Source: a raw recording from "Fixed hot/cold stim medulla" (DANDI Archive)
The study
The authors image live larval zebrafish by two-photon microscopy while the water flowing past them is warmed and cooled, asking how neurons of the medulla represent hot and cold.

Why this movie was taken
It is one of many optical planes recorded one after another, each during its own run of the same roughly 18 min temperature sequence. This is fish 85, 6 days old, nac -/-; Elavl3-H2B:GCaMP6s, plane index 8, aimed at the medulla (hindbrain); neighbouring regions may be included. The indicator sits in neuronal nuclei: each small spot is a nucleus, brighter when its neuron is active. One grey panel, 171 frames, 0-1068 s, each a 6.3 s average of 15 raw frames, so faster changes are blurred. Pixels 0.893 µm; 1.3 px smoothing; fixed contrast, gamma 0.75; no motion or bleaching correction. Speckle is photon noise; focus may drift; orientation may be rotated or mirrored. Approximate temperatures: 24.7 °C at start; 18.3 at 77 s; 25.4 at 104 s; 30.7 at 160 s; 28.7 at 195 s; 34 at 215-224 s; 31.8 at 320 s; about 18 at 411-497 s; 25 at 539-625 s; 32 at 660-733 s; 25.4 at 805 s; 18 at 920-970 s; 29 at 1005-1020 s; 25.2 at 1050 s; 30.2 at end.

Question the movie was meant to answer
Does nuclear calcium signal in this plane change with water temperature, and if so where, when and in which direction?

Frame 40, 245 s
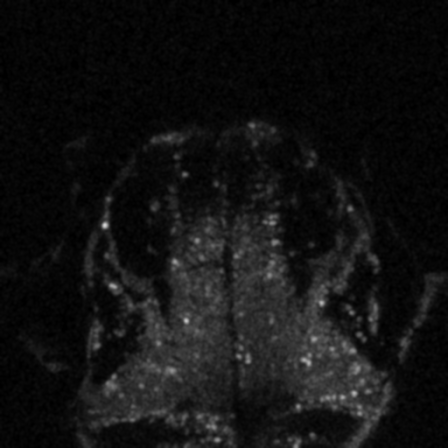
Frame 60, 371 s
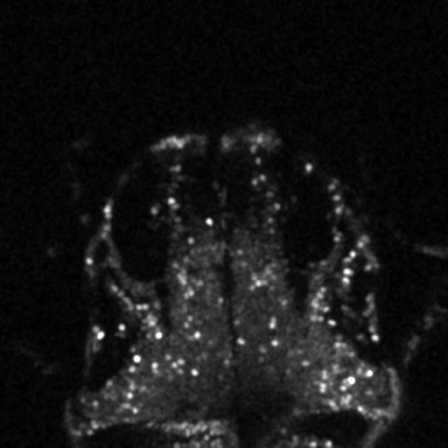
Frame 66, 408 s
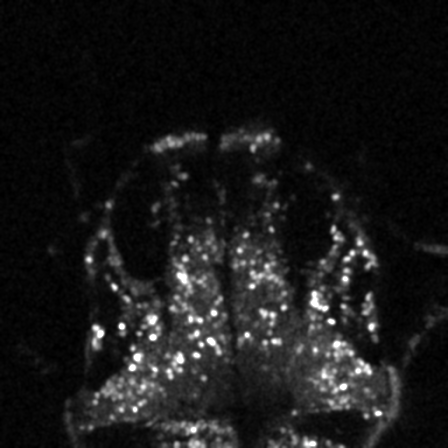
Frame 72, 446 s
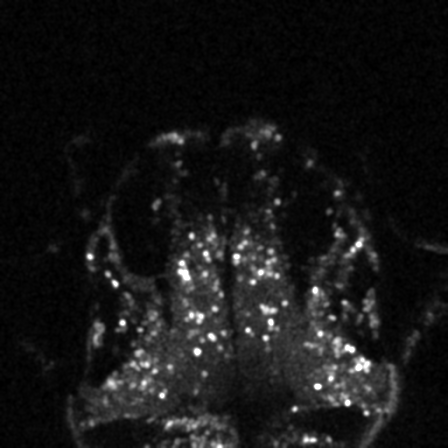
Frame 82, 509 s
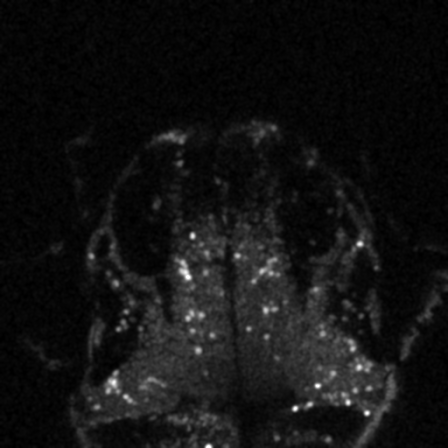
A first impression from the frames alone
A process-like streak glows on heating although the indicator should be nuclear. At 1068 s a thin, smooth, curved line is continuous with a column of bright nuclei. At 1005 s the same place looks beaded, and the notes report an elongated streak at 157, 207 and 647 s. A histone-tagged indicator should not fill a neurite. Candidates are indicator leaking into the process of a strongly expressing, heat-activated cell, an elongated or radial-glia-like nucleus, a tight row of nuclei, or nuclei smeared by movement during the average. It has no clear mirror partner, and it is absent in the cold peaks and not evident in the neutral burst at 591 s.

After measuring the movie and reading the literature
Heating-linked streak: nuclear row or nerve process?
In one larval zebrafish, each of five warmings to about 29 °C or more lit a 36-micrometre line on one side of the hindbrain for one or two frames; it is more likely a tight row of cell nuclei than a nerve fibre, but this recording cannot settle it.

What could not be tested comes first. Unaveraged frames, a z-stack, adjacent planes, a tail record and a cytosolic or glial label were all unavailable, and they are what would decide between a row of nuclei and a nerve process. The pixel test for separate beads did not support separate cells.

The streak itself is real. On the right side of the medulla a line about 36 µm long fills at least 80% of its path in 6 of 171 frames. These belong to five of five warming phases that reach about 29 °C or more, and to neither of two warmings from 18 to 25 °C. The same shape placed at 90 other sites was empty in all five events at 86 of them. Partial lighting, 48-65% of the path, also occurs at rest, at constant 25 °C and on cooling (19, 75, 591, 905 s), so the path is not exclusively heat-driven. All this is one plane of one fish.

Focus drift did not make it: tissue shifts with warming, but the frames either side of 1005 s have nearly the same shift and lack the full line. Gross motion did not make it: other nuclei stay round. Averaging matters for its appearance, though. Each frame pools 15 raw frames over 6.3 s with 1.3 px smoothing, which can fuse a row into a rod, and the one frame that looks smooth, 1068 s, also has a slight lengthwise blur (y/x 1.10).

I favour a row of nuclei, at about 60%. The line is as wide as a nucleus (mostly 5.5-6 px against 5.4), is beaded in five of its six frames, zigzags at 1005 s with spots beside it, and single spots on the path light without the rest. Lengthwise rows of co-active nuclei were seen in three of five other movies.

Two measurements go against this. The final frame is smoother than nearly all simulated single-file rows: 0.1-3.4% match without blur, 1.9-8.4% with 10% blur at 5-6 px spacing. And one fixed profile fits every tested event within noise. Indicator leaking into a thick process therefore keeps about 27%.

The line has no clear mirror partner, but plane tilt could explain that. Its link to movement is inference only.

The record does not mention it and no source paper was found. The nearest paper opened, PMC6134141, describes a medial hindbrain stripe locked to swim bouts. What is left as new is small: one probable row joining bursts on warming.

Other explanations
1. Indicator outside the nucleus in one thick process of a heat-recruited cell (about 27%). For: smoothness of frame 171; one profile fits all tested events within noise; continuous with bright cells at its upper end. Against: nuclear width, beads, zigzag and side spots, separate spots on the path at rest and in the cold. Decay was uninformative: tail percentile among nuclei 0.23-0.62 at six event frames, frame 27 uninterpretable.

2. Motion smear (about 7%), mainly as a contributor to frame 171: y/x is 1.10 there, and a brief lengthwise shift inside a 15-frame average could smooth a row. Against it as the whole cause: nuclei elsewhere stay round and the line with the same end bulb near (384,257) recurs in 5 events.

3. Static structure brought into focus by warming-related drift (about 3%). Against: frames 160 and 162 have nearly the same shift as 161 and lack the full line.

4. Glial or elongated nucleus (about 3%). Against: 36 µm is too long for one nucleus, and elavl3 drives neuronal expression (established knowledge).

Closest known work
Nearest: PMC6134141 (opened passages): a medial stripe of engrailed1b glycinergic hindbrain neurons locked to swim bouts; it also summarises the alternating stripes of Kinkhabwala et al. Same: a lengthwise cell group co-active in brief bursts. Different: visual stimulus, cytosolic GCaMP5G, cell type known. Left as new: only that a probable row in one plane of one fish joins bursts on warming.
PMC4978520 (opened passages): columns of similar neurons as hindbrain ground plan; escape circuit, no temperature.
PMC13719168 (opened passages): columns of spinal-projecting neurons in the medulla; anatomy only.
PMC10545542 (opened passages): medullary V2a neurons recruited during locomotion and steering; no heat.
PMC12151342 (opened passages): neurons encoding heat and motor activity, described as previously identified; no streak.
PMC11458748 (opened passages): H2B-GCaMP6s treated as nuclear; no leak into processes in the passages read.

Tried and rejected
Static structure plus focal drift: rejected. Motion smear as the whole cause: rejected by nuclear roundness. Fixed-profile test for separate beads: did not support them, noise too high. Decay of tail against nuclei: inconclusive. Row-smoothness simulation with blur and noise: went against the row for frame 171. Blind rod search: unspecific (0-34 hits a movie, including tissue edges) and did not list frame 171 among the printed hits, so not used. Displaced-path control: 86 of 90 empty, supports the observation. Mirror search: negative, tilt not excluded.

